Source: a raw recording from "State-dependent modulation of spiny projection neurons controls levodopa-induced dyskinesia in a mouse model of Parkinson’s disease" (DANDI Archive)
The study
The authors ask how acetylcholine release in the mouse dorsolateral striatum, and its control by dopamine D2 receptors, differ between unlesioned, parkinsonian (6-OHDA-lesioned) and levodopa-treated dyskinetic mice.

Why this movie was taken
It is one of many recordings across these states, not chosen for its content; this is an unlesioned wild-type male C57BL/6J control. Two-photon imaging (920 nm) of an acute sagittal slice shows virally expressed GRAB-ACh3.0, which brightens with extracellular acetylcholine. Columns are separate trials at one site (Slice2Roi1), left to right: no drug, 10 µM quinpirole (D2 agonist, 11 min after column 1), 10 µM sulpiride (D2 antagonist, 33 min); washout is not stated. Top: lightly smoothed fluorescence. Bottom: heavily smoothed dF/F against each trial's own pre-stimulus mean, black -10%, white +30%; detector background not subtracted. Contrast is shared across columns. One 1 ms, 0.3 mA pulse comes at 4.9 s in every panel, from an electrode about 200 µm away, out of view. 75 frames, about 0.2 s each, 0 to 14.77 s; 0.173 µm per pixel. Line scanning can put a straight band in the first post-stimulus frame. The field can shift between trials; motion and bleaching are uncorrected. No structures are labelled.

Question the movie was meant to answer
Does sensor fluorescence change after the pulse, when and where, and does this differ between the three bath conditions?

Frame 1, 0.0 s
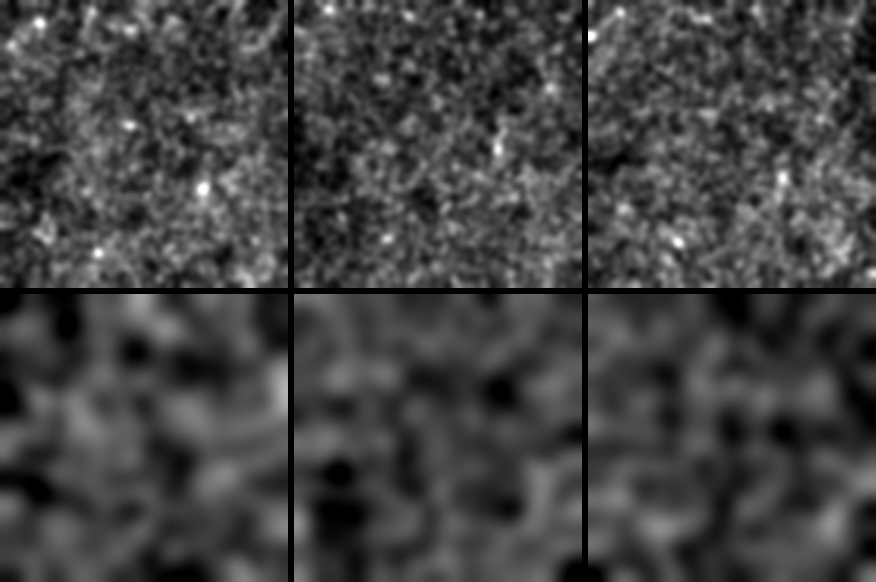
The tissue is dorsolateral striatal neuropil, where sparse, spontaneously active cholinergic interneurons spread dense axonal arbors among spiny projection neurons and dopamine axons. From other work, these arbors release acetylcholine, acetylcholinesterase rapidly breaks it down, and Gi/o-coupled D2 receptors on the interneurons restrain both their firing and their release. Acetylcholine in turn acts on nicotinic receptors on dopamine axons, so the two transmitters regulate each other.

The pulse at 4.9 s should excite local axons, probably cholinergic and dopaminergic together. Quinpirole tests how far D2 activation suppresses the evoked acetylcholine; sulpiride tests whether blocking the receptor relieves that brake, including any imposed by the slice's own dopamine.

For now all three trials are in their unstimulated state. GRAB-ACh3.0 marks a fine membrane meshwork with a few brighter puncta, perhaps processes with more sensor, and no cell body is clearly outlined. The dF/F is patchy around zero in every condition, with no coherent rise; such patches in a single dim frame are most likely photon noise rather than local release. Because each trial is scaled to its own pre-pulse mean, these maps cannot show whether the drugs changed tonic acetylcholine, only how each slice state departs from its baseline.

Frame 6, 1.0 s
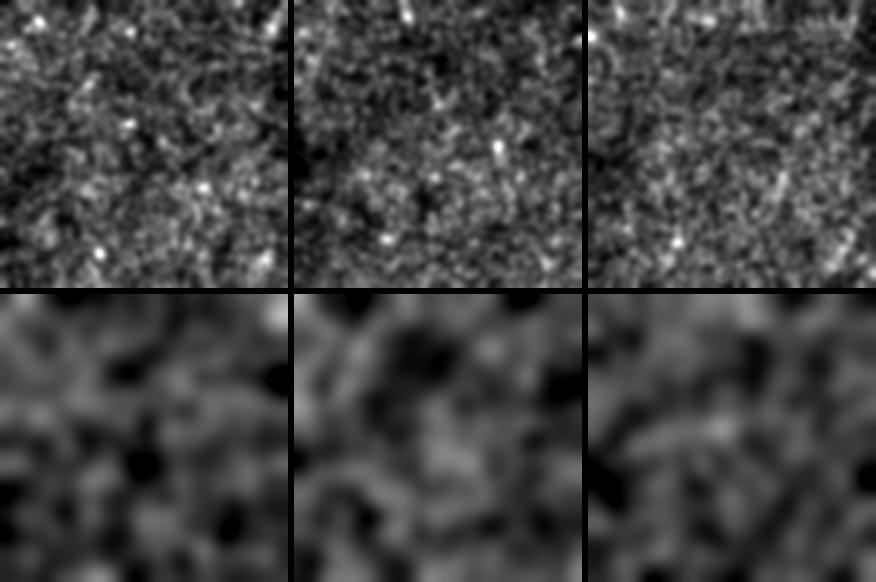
The neuropil stays at its pre-stimulus baseline in all three conditions, with no visible acetylcholine transient. The dF/F patches rearrange completely from one 0.2 s frame to the next, without spreading or decaying from a fixed site. This strengthens the photon-noise reading, although very small or brief local release could be hidden in it.

By contrast, several GRAB-ACh3.0 puncta recur in place, so they are probably real sensor-rich membranes or stable fluorescent deposits, not release events. A similar arrangement, slightly displaced, appears in the no-drug and sulpiride trials, suggesting that much of the same tissue was imaged in both.

From other work, cholinergic interneurons often fire spontaneously in slices. If they do here, unsynchronised release and fast acetylcholinesterase breakdown would give a roughly steady level, which each trial's normalisation removes. The flat baseline therefore does not show that the interneurons are silent, or that D2 drugs leave tonic acetylcholine unchanged.

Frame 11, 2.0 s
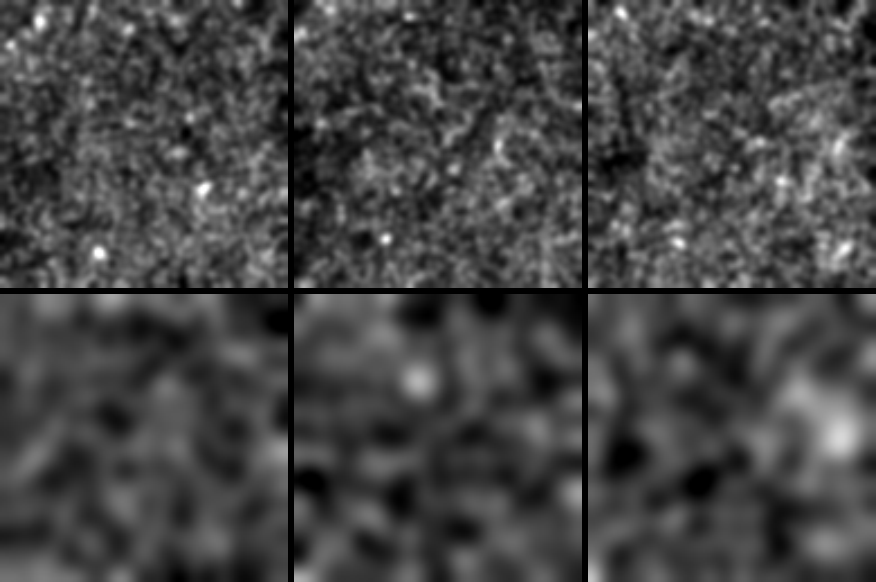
The neuropil as a whole stays near baseline in all three conditions, but under sulpiride GRAB-ACh3.0 brightens in one local patch at 2.0 s, almost three seconds before the pulse. The patch reaches about 20%, roughly six times the local noise, has a core about 3 µm across and coincides with brighter neuropil in the lightly smoothed image. It was absent 0.2 s earlier. Its texture partly follows membrane that is already visible at rest, and the field does not shift sideways, so neither photon noise nor lateral tissue movement explains it well.

The likelier biological reading is spontaneous acetylcholine release from a few varicosities of a cholinergic axon, which D2 blockade could favour by lifting dopamine's restraint. One event in one trial cannot establish that, and bright material crossing the focal plane remains possible. A small release could be cleared within one or two frames, so a short life would not decide the matter. The small round patch under quinpirole has no clear counterpart in the lightly smoothed image and is within noise.

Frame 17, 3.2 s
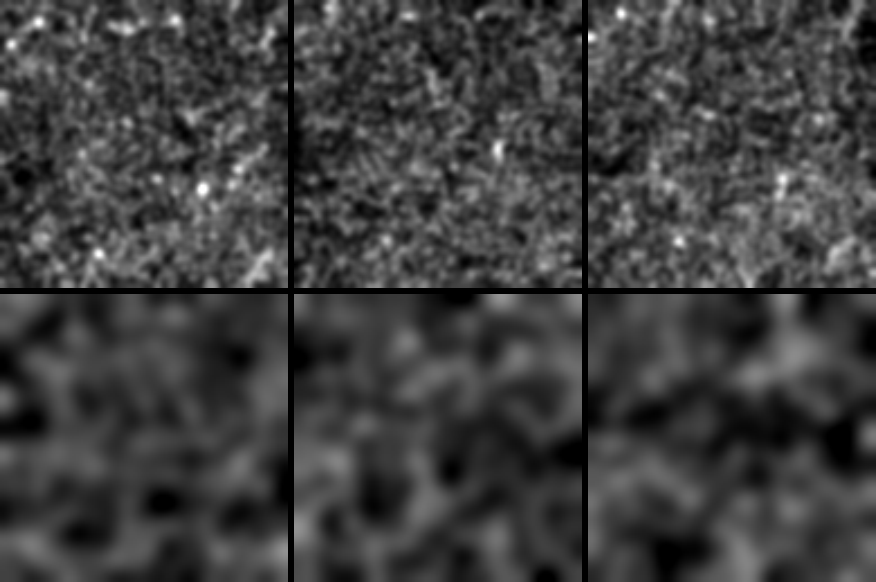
The neuropil remains at its unstimulated baseline in all three conditions, and the local brightening under sulpiride has not recurred. The patch of 2.0 s was gone one frame later, and by 3.2 s part of the same site is below baseline, within ordinary flicker. The rapid loss does not rule out release. From other work in dorsolateral striatal slices, inhibiting acetylcholinesterase prolongs the GRAB-ACh3.0 signal after a single pulse (PMC13449880), so in normal tissue the signal follows clearance and is not simply held up by slow unbinding. A brief release from a few varicosities could therefore fade between frames.

Spontaneous release is thus a fair candidate, though bright material crossing the focal plane would look the same, and one event cannot show that D2 blockade disinhibited the axons. Several GRAB-ACh3.0 puncta keep their places in every trial, so the tissue is steady. Against this background, a response to the pulse should stand out by covering much of the field at once.

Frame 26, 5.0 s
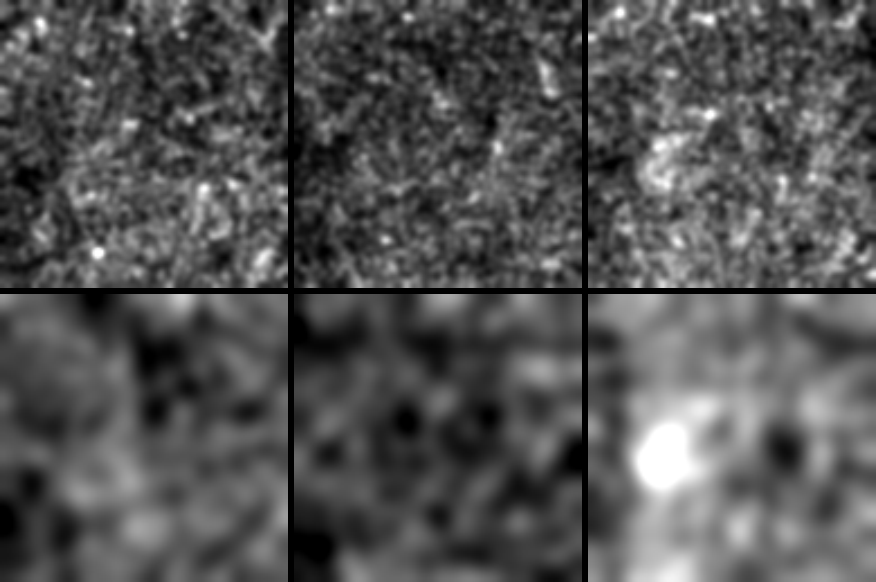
Acetylcholine has just been released without drug and, much more strongly, under sulpiride. In the first frame after the pulse, GRAB-ACh3.0 averaged over the field rises by about 10.6% under sulpiride and 2.8% without drug, roughly 15 and 5 times each trial's frame-to-frame noise; under quinpirole it does not move. In both responding trials the edge of the field that was scanned first is still near baseline and the rise starts at similar scan lines, so that dark strip marks the time before release, not silent tissue.

Under sulpiride, one site about 5 µm across saturates the dF/F scale, brightening by about 45% where other tissue on the same scan lines gains about 15%. The crescent that lights up there follows membrane already faintly visible at rest, so the site probably lies beside a dense group of releasing varicosities, caught near the response's peak. A weaker patch beside it at 4.8 s may be chance or spontaneous release.

The order, sulpiride above no drug above quinpirole, is what D2 restraint of release predicts. A pulse's own dopamine probably acts through D2 too slowly to limit the first release, so sulpiride may be lifting a standing brake, or residual quinpirole's effect. Single trials cannot exclude variable axon recruitment.

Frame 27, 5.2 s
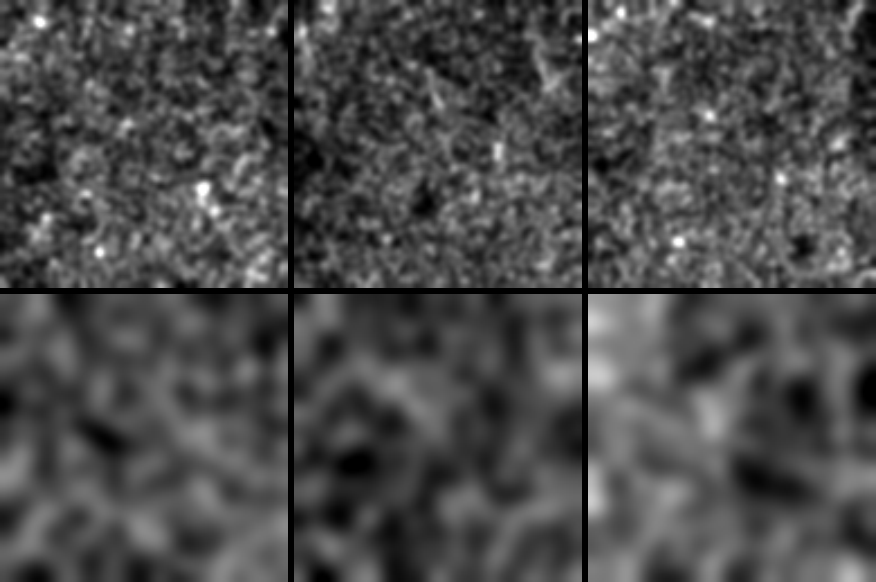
The evoked acetylcholine is being cleared. Under sulpiride, field-average GRAB-ACh3.0 falls from about 10.6% to 4.1% above baseline within one frame, and without drug a smaller rise remains, about 2.2%. Both are still several times the noise, while quinpirole stays at baseline. Because the tissue is scanned line by line, the change across each sulpiride frame is also a time course: after its peak the signal falls with a time constant near 0.1 s, and the first lines of this frame continue the decline from the last. That is why the side still dark at 5.0 s is now modestly bright and parts farther across have returned toward baseline.

The saturated site has fallen to about the level of other tissue on its scan lines. That fits fast removal of a high local acetylcholine peak by acetylcholinesterase and diffusion, and needs no debris or movement; the sensor-rich puncta have not shifted. From other work in striatal slices, inhibiting acetylcholinesterase prolongs this sensor's signal (PMC13449880).

The conditions still differ in the direction D2 restraint predicts, with quinpirole showing no response.

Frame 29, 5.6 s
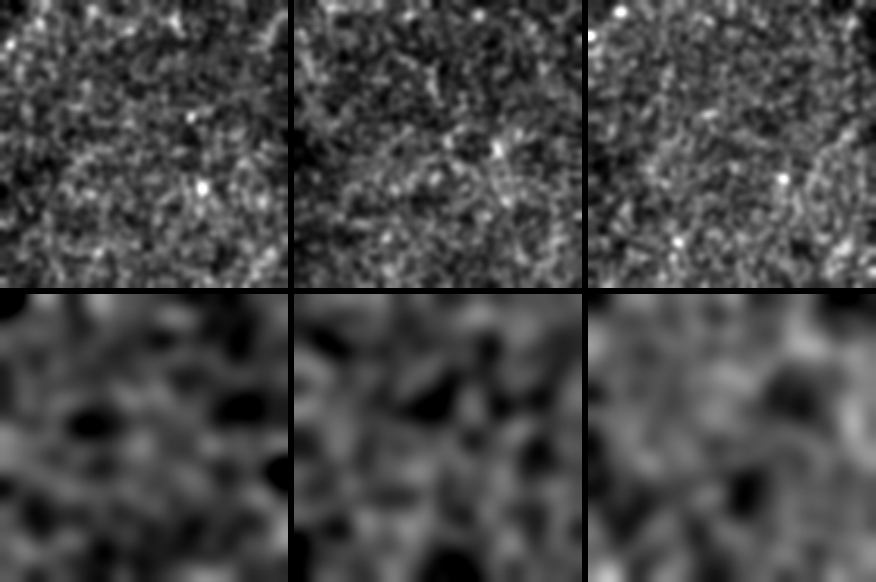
Under sulpiride, acetylcholine appears to be rising a second time. Field-average GRAB-ACh3.0 had fallen to about 1.7% above baseline at 5.4 s, then climbs to 3.4% at 5.6 s, about five times the noise. Much of the field is modestly raised, including the side farther across, and the last lines scanned are the brightest. A single release followed by breakdown would only fall, so renewed release is the simpler biological reading: cholinergic interneurons perhaps firing again after the pulse. From other work, one spike in a striatal cholinergic interneuron can pause its neighbours, and the pause is often followed by faster firing (PMC7547109). The movie reports no spikes, so that cause is a guess. The stable puncta argue against lateral drift.

Without drug, the small evoked rise is over: the field average is slightly below baseline at 5.4 and 5.6 s, too little to call a cholinergic pause. Quinpirole remains at baseline, with no first or second response.

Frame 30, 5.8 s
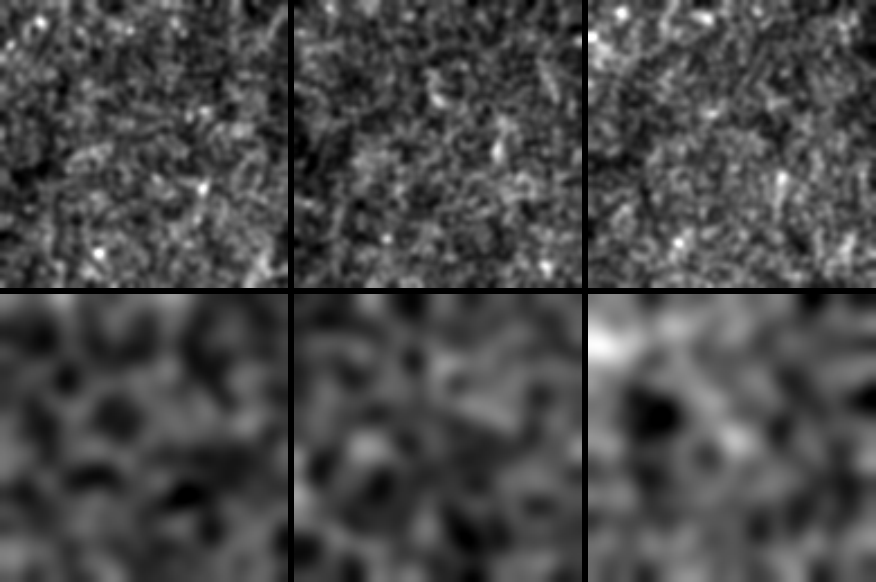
Under sulpiride the second rise in acetylcholine reaches its peak. Field-average GRAB-ACh3.0 is about 4.2% above baseline, six times the noise. Read along the scan, the signal that was climbing at the end of the previous frame is highest in the first lines of this one, then falls toward baseline across the field. The bright patch at the field's edge beside a sensor-rich punctum lies on those first lines, where tissue well away from it is also raised, so it is probably a local maximum within a wider release event. The neighbouring dark spot is within ordinary noise.

This peak comes about 0.75 s after the first, too late for direct excitation of axons by the pulse, so it probably reflects network activity, such as interneurons firing again after a pause. A late shoulder at a similar delay also appears in a drug-free recording from a lesioned mouse, so it need not require D2 blockade. Still, blocking D2 receptors enhances the acetylcholine rebound in behaving mice (PMC9363114), and here neither the no-drug nor the quinpirole trial shows a second rise.

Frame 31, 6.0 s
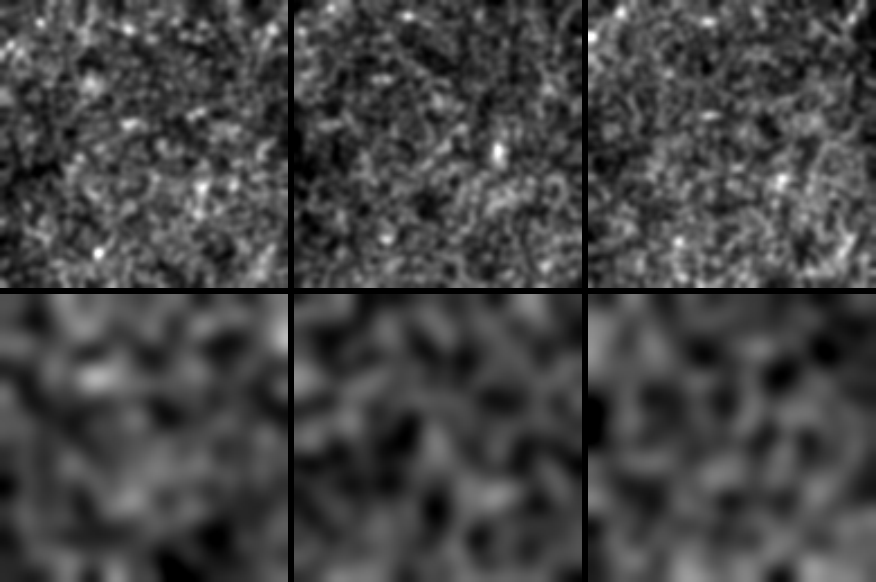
Under sulpiride the second acetylcholine rise has been cleared as quickly as the first: about 1.1 s after the pulse, field-average GRAB-ACh3.0 is only about 0.9% above baseline, close to noise. The patch at the field's edge has dropped to a weak residue while the sensor-rich punctum beside it remains, as expected if that bright neuropil reported acetylcholine and the punctum is stable material. The dark spot of 5.8 s has recovered, in keeping with noise.

Without drug, a small patch brightens at the field's border, but the field average is barely raised, and the patch is no stronger than the largest noise excursions seen there. Under quinpirole the neuropil still only flickers.

So far, the pulse has been followed by a small brief rise without drug, none under quinpirole, and a large rise with a second phase under sulpiride. That order fits D2 receptors restraining acetylcholine release, although each condition is one trial.

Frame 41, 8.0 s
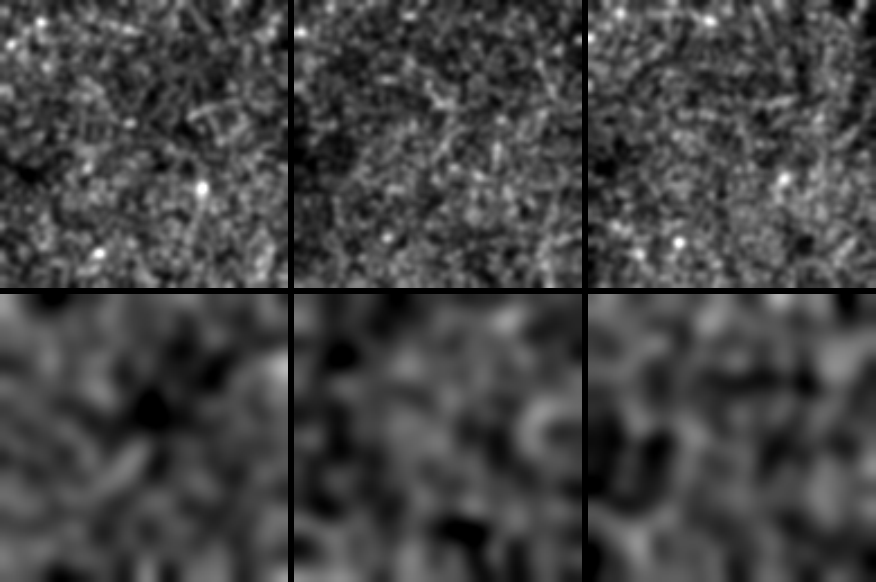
Under sulpiride a little acetylcholine lingers or is released again. Field-average GRAB-ACh3.0 rises to about 1.9% at 6.2 s and 2.7% at 6.4 s, then averages near 1% until about 7.8 s before settling at baseline. The 6.4 s rise is small but about four times the noise, so it may be a third, weaker round of interneuron firing or a slow tail of unsynchronised release. The no-drug and quinpirole fields show no comparable rise, and the small no-drug border patch of 6.0 s has gone.

From other work, synchronous activation of cholinergic interneurons can be followed by a firing pause, partly shaped by dopamine through D2 receptors, which would lower acetylcholine across the field. No trial shows a clear undershoot; the dark patches at 8.0 s are local and within noise, and a shallow pause could still be hidden.

Most sensor-rich puncta persist. The elongated one under quinpirole brightens and dims by no more than photon noise predicts, so its flicker carries no release or focus signal.

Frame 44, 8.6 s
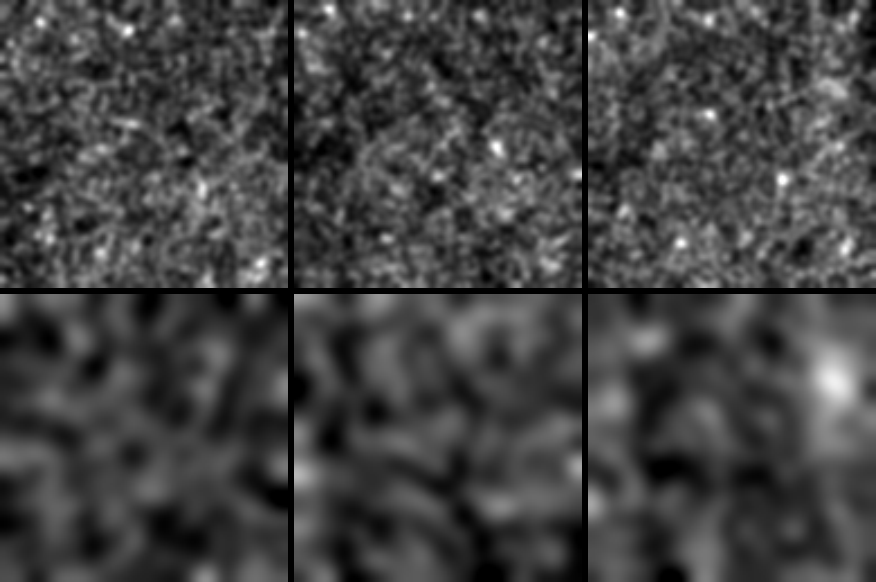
Under sulpiride, GRAB-ACh3.0 brightens locally again, although the neuropil as a whole does not gain acetylcholine. A compact patch about 3 µm across appears at 8.4 s and is gone at 8.6 s, when another of similar core size appears nearer the field's edge. Each reaches about 20 to 24%, five to six times the local noise. The later patch partly follows the resting membrane pattern, as sensor brightening should; the earlier one shows no such match. Spontaneous release from separate cholinergic varicosities, perhaps favoured by D2 blockade, is a reasonable candidate, since the evoked signal here also fell mostly within one frame. Bright material crossing the focal plane cannot be excluded. With the similar patch at 2.0 s, these events do not follow the pulse, unlike the field-wide rise at 5.0 s.

The no-drug and quinpirole neuropil stays near baseline, with no interior patch standing clear of noise. The elongated punctum under quinpirole is somewhat brighter from 8.2 s, still within photon noise.

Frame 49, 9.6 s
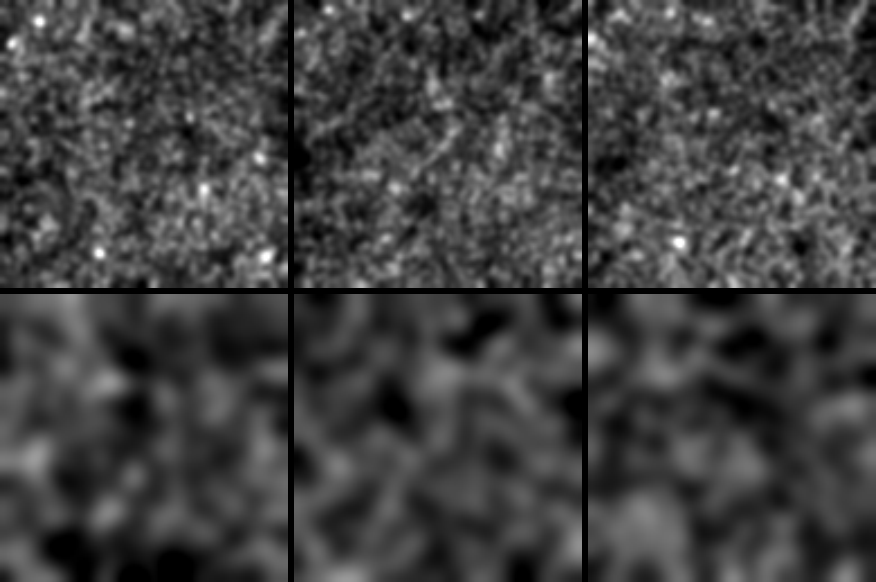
The neuropil is back at its unstimulated acetylcholine level in all three conditions. The bright sulpiride patch was gone by 8.8 s, one frame after it appeared. That speed does not argue against release, since the acetylcholine evoked by the pulse under sulpiride also lost most of its signal in 0.2 s. The weaker elevations at 9.0 to 9.6 s are no stronger than flicker.

The sulpiride trial has therefore shown three strong local events unconnected with the pulse, at 2.0, 8.4 and 8.6 s, against none so far inside the other two fields. Occasional spontaneous release from individual varicosities, more frequent when D2 receptors are blocked, would fit. Three events in one trial are too few to show a drug effect, and bright material crossing the focal plane would also be brief. The sensor-rich puncta stay in place, so lateral movement of the tissue is not the cause.

Under quinpirole the elongated punctum fades by 9.6 s with no matching change around it, by no more than photon noise allows.

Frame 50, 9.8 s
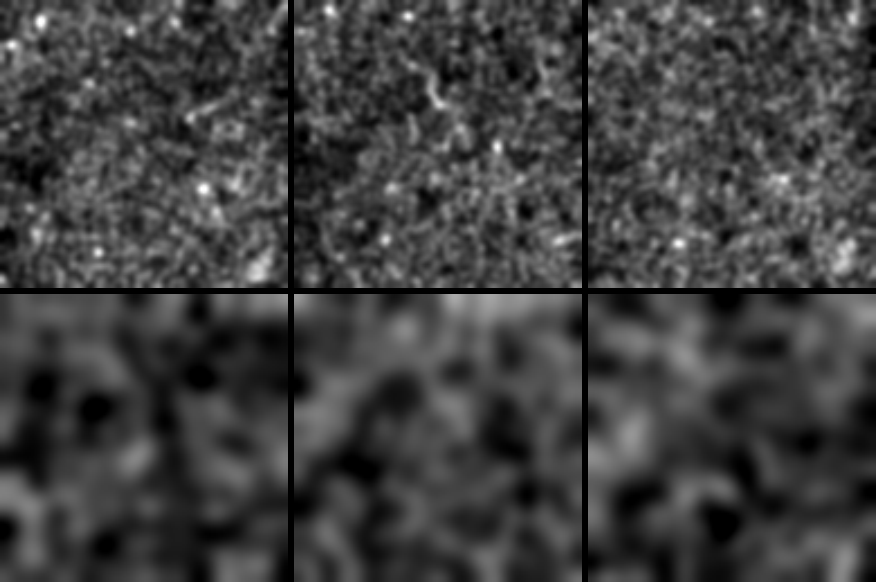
The neuropil stays at its unstimulated level almost five seconds after the pulse, with no coherent acetylcholine rise in any condition. Under quinpirole, a thin, wavy process stands out where only a short bright segment was distinct 0.2 s earlier. Without drug, a short thin process also becomes clearer. These are probably fine neurites bearing GRAB-ACh3.0 that are present throughout and emerge from photon noise only in some frames. Released acetylcholine should also brighten neighbouring membrane, yet the dF/F shows no matching rise along them.

Under quinpirole, dF/F rises along one field border, but the lightly smoothed image shows no clear counterpart; noise is larger at the border, so release is unlikely, especially with D2 receptors activated. Under sulpiride, the lower punctum persists and weak patches merely rearrange, as expected once the evoked acetylcholine has been cleared.

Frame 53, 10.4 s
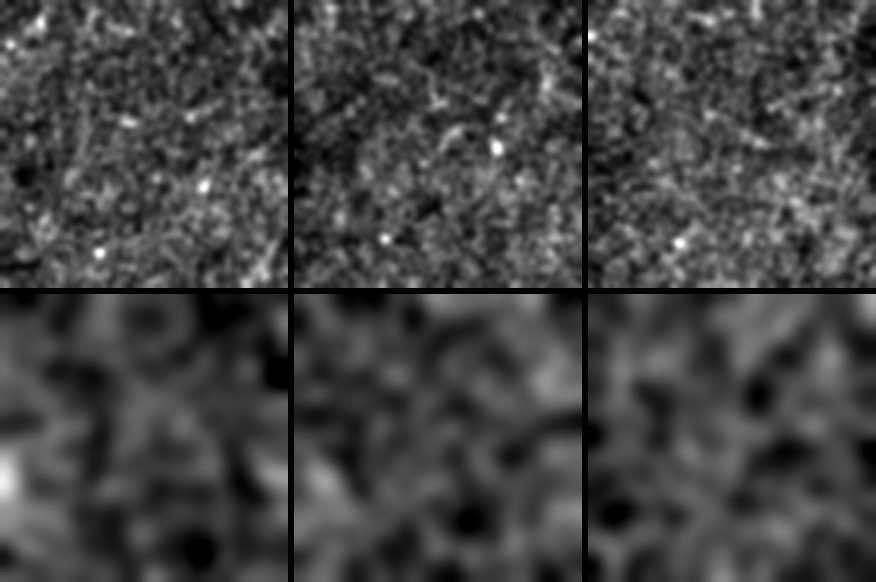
The neuropil remains at its unstimulated level more than five seconds after the pulse, with no coherent acetylcholine rise in any condition. The strongest change is without drug, where a patch at the field's border nearly saturates the dF/F at 10.4 s. Much of that site was below baseline 0.2 s earlier, the lightly smoothed image shows no clear matching structure, and the same scan lines elsewhere do not change. Smoothing leaves more noise at the border than in the interior, and the patch is about four times the noise there, so chance is likelier than release from a nearby varicosity. It is therefore weaker evidence of release than the interior patches under sulpiride, which stood five to six times above their local noise.

The sulpiride field is quiet at 10.4 s. Under quinpirole, the wavy process breaks into fragments while the elongated punctum dims and rebrightens, again within photon noise.

